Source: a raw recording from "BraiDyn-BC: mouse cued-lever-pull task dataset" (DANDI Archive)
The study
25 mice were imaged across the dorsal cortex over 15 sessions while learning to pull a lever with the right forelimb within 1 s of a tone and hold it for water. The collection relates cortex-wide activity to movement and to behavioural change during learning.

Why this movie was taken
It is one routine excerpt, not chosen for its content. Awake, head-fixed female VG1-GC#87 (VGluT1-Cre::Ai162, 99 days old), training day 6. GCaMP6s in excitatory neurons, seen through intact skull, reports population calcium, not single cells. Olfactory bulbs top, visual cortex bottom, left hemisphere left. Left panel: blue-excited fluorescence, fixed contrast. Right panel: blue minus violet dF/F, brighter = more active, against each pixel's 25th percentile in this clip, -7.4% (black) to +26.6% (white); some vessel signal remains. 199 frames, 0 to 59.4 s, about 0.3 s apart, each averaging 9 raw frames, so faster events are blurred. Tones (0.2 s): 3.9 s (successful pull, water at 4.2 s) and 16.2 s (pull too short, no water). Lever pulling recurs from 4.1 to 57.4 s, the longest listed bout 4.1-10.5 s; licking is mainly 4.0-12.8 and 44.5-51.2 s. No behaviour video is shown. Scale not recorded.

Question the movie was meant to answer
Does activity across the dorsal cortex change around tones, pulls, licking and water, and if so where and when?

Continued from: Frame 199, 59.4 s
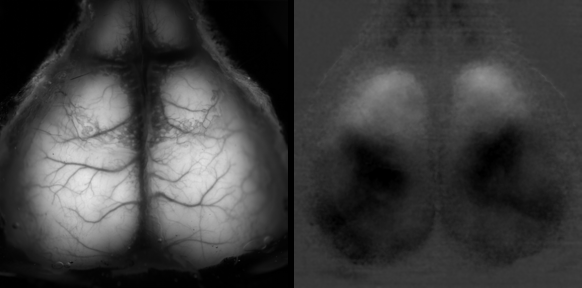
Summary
VGluT1 excitatory neurons across the dorsal cortex work as coupled territories, linked in other work by corticocortical, callosal and thalamic connections; GCaMP6s pools their spiking over about a second. Here they never settled, and their swings followed the animal's movement. Both hemispheres surged at 4.5 s after the first tone and at 16.5 s with the second; surges without tones near 13, 20, 23, 30, 35.7, 40.5, 44.7, 51.3 and 54.6 s each came with or just after a self-initiated pull. Of 18 listed pull onsets, 16 came with a clear rise in the average cortical signal, about three times the chance rate. Frontal cortex often rose up to a second or more before the pull and fell first, while limb and trunk somatosensory cortex, and sometimes visual cortex, crested later (13-14, 17-18.6, 41-42 s). Limb and trunk activity tracked the load sensor's body movement closely (correlation 0.82 over 2 s bins). In other work, locomotion likewise activates fore- and hindpaw cortex (PMC10592480). Deep troughs followed many surges (22.2, 39.3, 42.6, 46.8 s), probably from reduced firing, with blood inflow possibly adding. The order varied, and some pulls (32.5, 37.2, 57.1 s) drew only weak responses.

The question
The movie answers yes for pulls and only partly for the rest. Activity rose broadly on both sides, not just opposite the pulling forelimb. Around the second tone, a frontal rise begun by 14.4 s, while the body was nearly still, had crested before the tone; with the lick and pull it became nearly cortex-wide at 16.5 s. In the first trial, tone, lick, pull and water fell within 0.3 s and cannot be separated. The second shows that water is not required. In two other sessions of this mouse, pulls were followed by a clearer cortical rise than missed tones, which argues that movement contributes more than sound. Frontal activity reached baseline by 6.0 s and was low at 46.2 s despite continued licking, so licking alone does not sustain it. Licks, pulls and body movement usually coincide, and sinus flashes at many pull onsets (4.5, 16.5-16.8, 19.5, 21.0, 22.8, 35.4, 40.5, 44.7 s) mark some contamination, so the cause cannot be pinned to one action.

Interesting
1. Frontal activity often built while the body was still and limb cortex was suppressed, before pulls (15-15.9, 28.8-29.7, 43.5-44.4, 53.1-54.3 s). This could be movement preparation, whisking or a quiet-state fluctuation that happens to end in action. I am confident of the order in these cases, though not every pull shows it. Many pulls with face video, then brief frontal silencing, would test this.

2. The olfactory bulbs often brightened as frontal cortex fell, but they do not simply oppose it: their signal rose about a second after frontal cortex and almost together with limb cortex, and with body movement. Sniffing during movement, arousal or slow blood signals might link them. That lag was not consistent in two other sessions of this mouse, so confidence is low; nasal airflow and pupil recordings, with calcium-independent fluorescence controls, would help.

3. Limb and trunk cortex fell far below baseline when movement paused, while frontal cortex rose (28.5-29.4, 53-54, 59.1-59.4 s). This could reflect lost limb feedback, inhibition or delayed blood inflow. The link of limb activity to body movement also appeared in two other sessions of this mouse. I am confident of the signal dip, but less so of reduced firing; electrical recordings with independent blood-volume imaging would separate these.

